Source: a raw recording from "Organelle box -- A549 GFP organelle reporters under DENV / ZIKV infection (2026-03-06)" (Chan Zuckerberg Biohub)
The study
Live human lung adenocarcinoma cells (A549), each well carrying one GFP-tagged organelle marker, were imaged in 3D every 6 h on a spinning-disk confocal under four conditions: two uninfected replicate wells, Dengue virus and Zika virus. For this marker there are 17 uninfected, 9 Dengue and 8 Zika fields.

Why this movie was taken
It is one uninfected control field (well A4), for comparison with infected wells; it was not selected for any event. Two grey panels show the same field. Left: GFP-tagged ATG101, a marker for autophagosome formation sites, as a maximum projection that may not span the cells' whole depth; shown reduced in size with gamma 0.7 and fixed contrast, so the brightest parts can saturate. Right: label-free phase reconstructed from brightfield, one plane only. No nuclear, membrane or virus channel is shown. Scale 0.353 µm per pixel. Only 4 frames, at 0, 6, 12 and 18 h after the first frame; cells can move, divide or detach unseen between them. Bleaching, drift and focus are not corrected. Fields of one well may overlap and are not independent replicates.

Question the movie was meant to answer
Without virus, how do the ATG101 signal (level and distribution) and the cells' shape, number and coverage compare across the 18 h?

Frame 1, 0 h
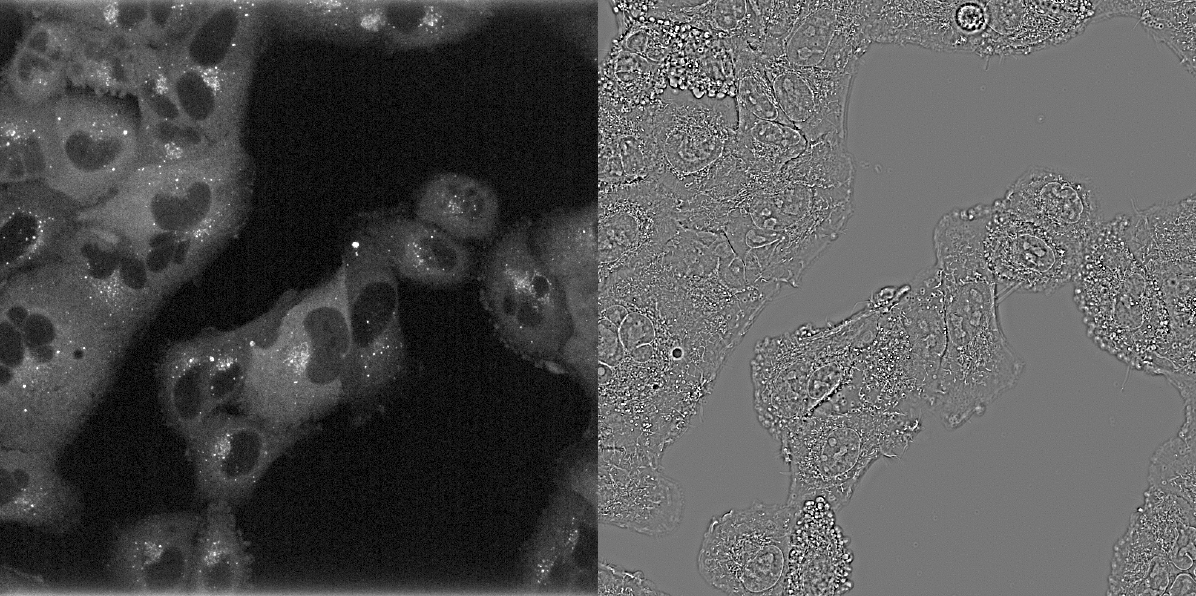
A549 cells, an epithelial line from a lung adenocarcinoma, are growing here as cohesive islands separated by bare substrate, and this uninfected well sets the baseline for the Dengue and Zika wells. ATG101 pairs with ATG13 in the ULK1 complex, together with FIP200. In other mammalian cells, this complex is mostly cytosolic when nutrients are plentiful; when mTORC1 activity falls it gathers, usually briefly, at ER-associated sites where autophagosomes form.

At 0 h most ATG101 appears dispersed: a cytosolic haze fills each cell, while the nuclei are darker, indicating relative exclusion. Haze brightness differs between neighbours, probably through unequal expression or cell thickness. Nearly every cell also holds puncta, some scattered but many clustered beside the nucleus, in one cell within the concavity of a kidney-shaped nucleus. These may be basal initiation sites, but a dense juxtanuclear cluster could also reflect tagged protein in endosomes or lysosomes, or autofluorescence; one frame cannot show turnover or autophagic flux.

The cells are mostly flat and spread, with close contacts and thin margins facing the gaps. Several nuclei are lobed or grouped, suggesting multinucleation in some cells, and a few cells are coarsely granular. The open space leaves room for spreading, migration and division over the next 18 h.

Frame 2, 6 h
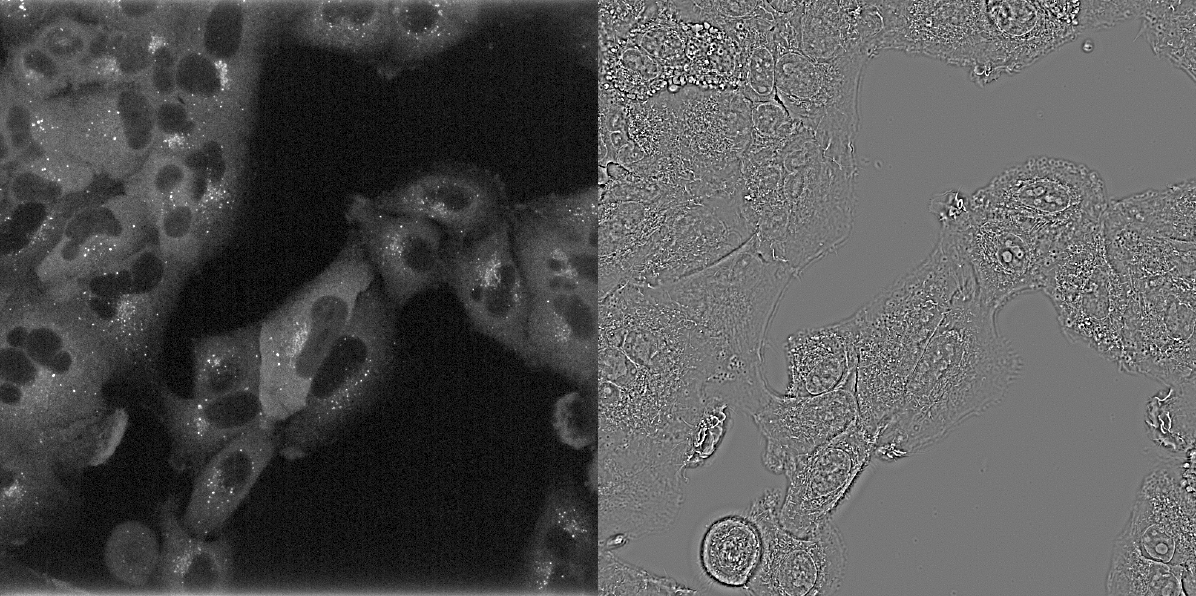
The islands are spreading and joining; cells covered a little over half the field at 0 h and now cover just over 60%. The large left island has pushed a thin lamella, clearest in phase, across the gap until it meets or nearly meets the central island, whose upper cells have broadened their earlier narrow contact with the right-hand neighbours. Curled, ATG101-haze-containing margins are probably membrane ruffles or folded, retracting edges. The brightest central cell and its nucleus have elongated, so remodelling occurs within islands too. Near the bottom, a coarsely granular cell has apparently flattened, so its granularity was probably not early death.

ATG101 remains mostly cytosolic, with similar overall haze and no field-wide gain in puncta. The juxtanuclear clusters persist; since individual initiation sites in other cells usually last only minutes (about 3 min for ATG13 [PMC7138195]), this implies continual renewal or longer-lived labelled compartments, which 6 h sampling cannot separate. The grouped nuclei at the left edge also persist, supporting a multinucleated or multilobed cell.

Next to the flattened cell, a flat neighbour has apparently rounded up. Its clustered puncta have given way to nearly even haze, and no distinct dark nucleus is visible, as expected if the nuclear envelope has broken down and ATG101 mixes throughout the cell. Mitosis is therefore likely, but early detachment is possible, and puncta could lie outside the projected depth.

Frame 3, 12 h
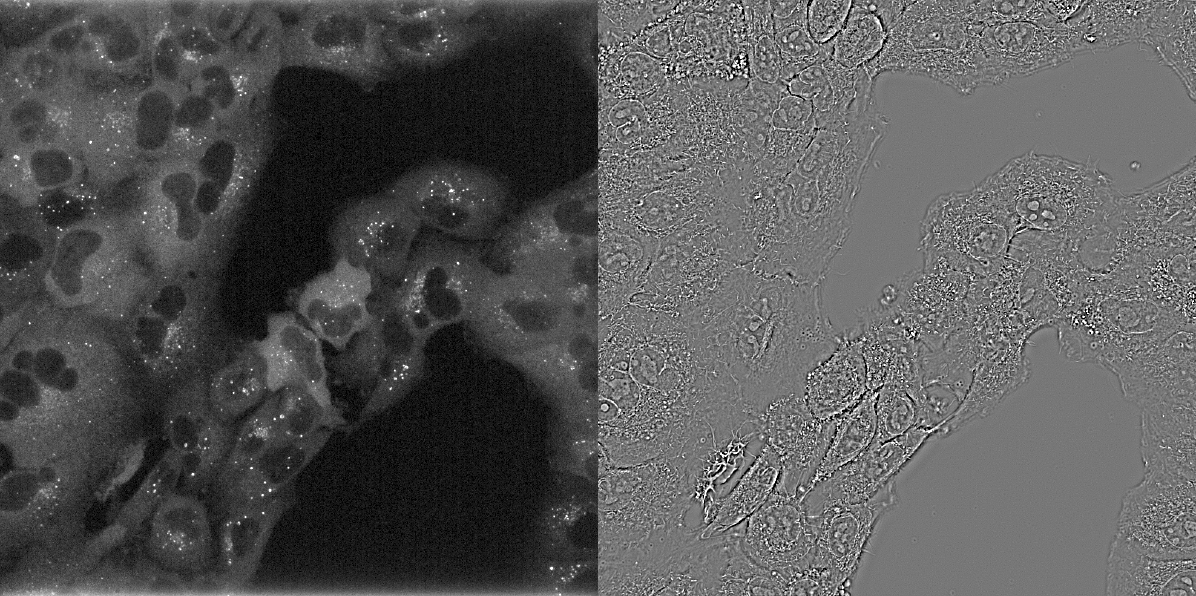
The islands have merged into a more continuous sheet by spreading and apparently by division, and cover rises to about 72% of the field. The left island's lamella has become broad contact with the central cells, closing the lower part of the gap, and cells along the right side have also spread, so the bare areas are shrinking. The junction has become crowded: between the bright cells and the lower gap, several compact or narrow cells have refractile borders.

Where there was one bright, elongated central cell, two adjacent, similarly bright cells now each have a nucleus. They are most likely daughters sharing the parent's ATG101 pool, since each is roughly half its size and their combined signal nearly matches it, although the division happened between frames. The central group as a whole has gone from about seven cells to nine or ten, so other divisions, or cells moving in, are likely. The rounded cell near the bottom is gone, and cells with clustered puncta occupy its neighbourhood. This fits mitosis and respreading better than death, but lineage is uncertain.

ATG101 haze remains comparable, and puncta persist as scattered dots and juxtanuclear clusters, with no clear field-wide shift toward autophagy initiation. A curled left margin is present again, favouring a stable fold over a brief ruffle, though ruffling could have been renewed.

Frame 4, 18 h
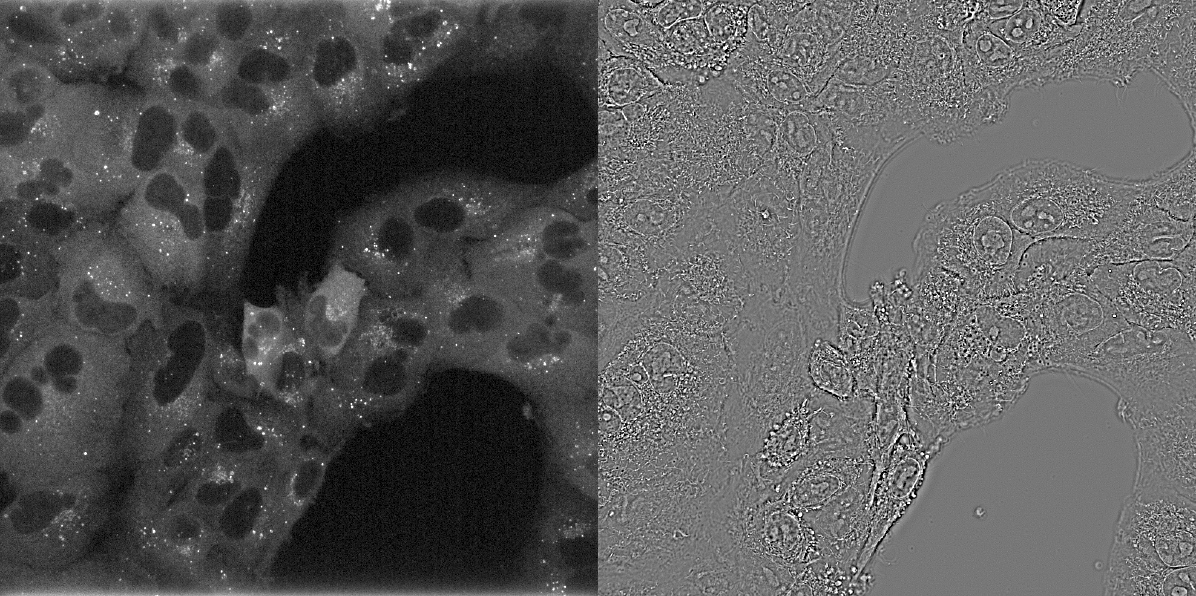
The sheet keeps closing over bare substrate, to nearly 80% cover. More of the gain is around the upper gap, where the top cells have spread downward and the left island's edge has advanced, than around the lower one. The left island's margin is now a smooth, concave arc, and much of the lower gap is also smooth-edged, whereas the top cells' margin stays irregular and the central cells bulge into the upper gap. In other epithelia, concave edges tend to advance by purse-string-like contraction and convex ones by lamellipodial crawling [PMC12527913]; both may operate here, but actin is unlabelled. Where the islands meet, cells remain crowded and refractile, with ragged processes facing the upper gap and one slender cell drawn out along the lower gap.

The two bright cells, probably the same pair, now have dimmer cells between them, though their centres are still about 30 µm apart. One now has several rounded, nucleus-like compartments, suggesting a lobed or fragmented nucleus; the other holds clustered puncta in its nuclear concavity, where puncta were scattered before. The left-edge multinucleated or multilobed cell persists.

The curled margin is no longer recognisable, so that fold was not lasting. ATG101 remains largely cytosolic with juxtanuclear puncta, and slight haze or puncta differences could reflect cell thickness or focus. Growth toward confluence therefore came with no clear field-wide change in ATG101 puncta, although neither turnover nor flux was measured.

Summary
ATG101 belongs to the ULK1 complex, which in other mammalian cells is mostly cytosolic and gathers at ER-associated sites to start autophagosomes. In these uninfected A549 cells, most ATG101 stayed cytosolic and relatively excluded from nuclei for 18 h, with scattered and juxtanuclear puncta throughout. Either autophagosome initiation is continually renewed at a low level or the tag marks longer-lived compartments.

Meanwhile, separate islands became a nearly continuous sheet. At 0 h bare substrate separated the left island from the central cells, which only narrowly touched those on the right. By 6 h the left island had extended a lamella toward the central island, and one cell near the bottom had rounded up. By 12 h the lamella had become broad contact with crowded, refractile cells at the junction, the rounded cell was gone, and two bright cells stood where one had been, probably daughters. By 18 h two smaller gaps remained, with the left island's edge a smooth arc, and the junction was still crowded. Spreading and probable division both contributed to closure, but neither was followed continuously.

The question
This movie answers the question partly. Coverage is clearest: cells occupied about 55–58% of the field at 0 h, 60–64% at 6 h, 72% at 12 h and 79% at 18 h. Two other uninfected fields, one from this well and one from the other, also filled in. Cell number probably rose, with the central group going from about seven cells to nine or ten between 6 and 12 h, but without nuclear or membrane labels, and with cells crossing the field edge, it cannot be counted reliably. Most cells stayed flat and spread, while those at the junction were narrow or compact from 12 h.

Cytosolic ATG101 was broadly similar in all four frames: median haze above background varied by about 10%. Detected puncta rose in number only as covered area rose, staying near 21–22 per 1000 µm² at one detection threshold. Modest changes could be hidden by thickness, focus, bleaching or projected depth. One field cannot represent uninfected wells or show autophagic flux.

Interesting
1. A left-edge cell keeps several nuclei or nuclear lobes from 0 to 18 h. It may be polyploid after failed cytokinesis or cell fusion. Phase outlines several bodies separately, which favours multinucleation, but thin connections could be missed. A DNA dye with membrane and lamin markers would separate nuclei from lobes; frequent imaging could reveal their origin.

2. The rounded cell at 6 h has nearly even ATG101 haze, few puncta and no distinct dark nucleus, which fits mitosis. In other cells ULK1 and ATG13 are diffuse in mitosis [PMC7282624]. One group concludes that CDK1 suppresses autophagy initiation then [PMC7138195], while another reports that CDK1 phosphorylation of ULK1–ATG13 promotes mitotic autophagy [PMC7282624]. Puncta might therefore disperse at mitosis without settling whether flux falls. My confidence is low: this is one cell, and puncta may lie outside the projection. Imaging full-depth stacks every few minutes with a histone marker would test it, adding FIP200 to identify initiation sites.

3. One bright cell, probably a daughter, shows several rounded, nucleus-like compartments at 18h. Faulty chromosome segregation, nuclear lobing, early death or vacuoles could explain them; I cannot choose. DNA, lamin and caspase reporters would distinguish these, and comparing cells across expression levels would test whether high ATG101 contributes.

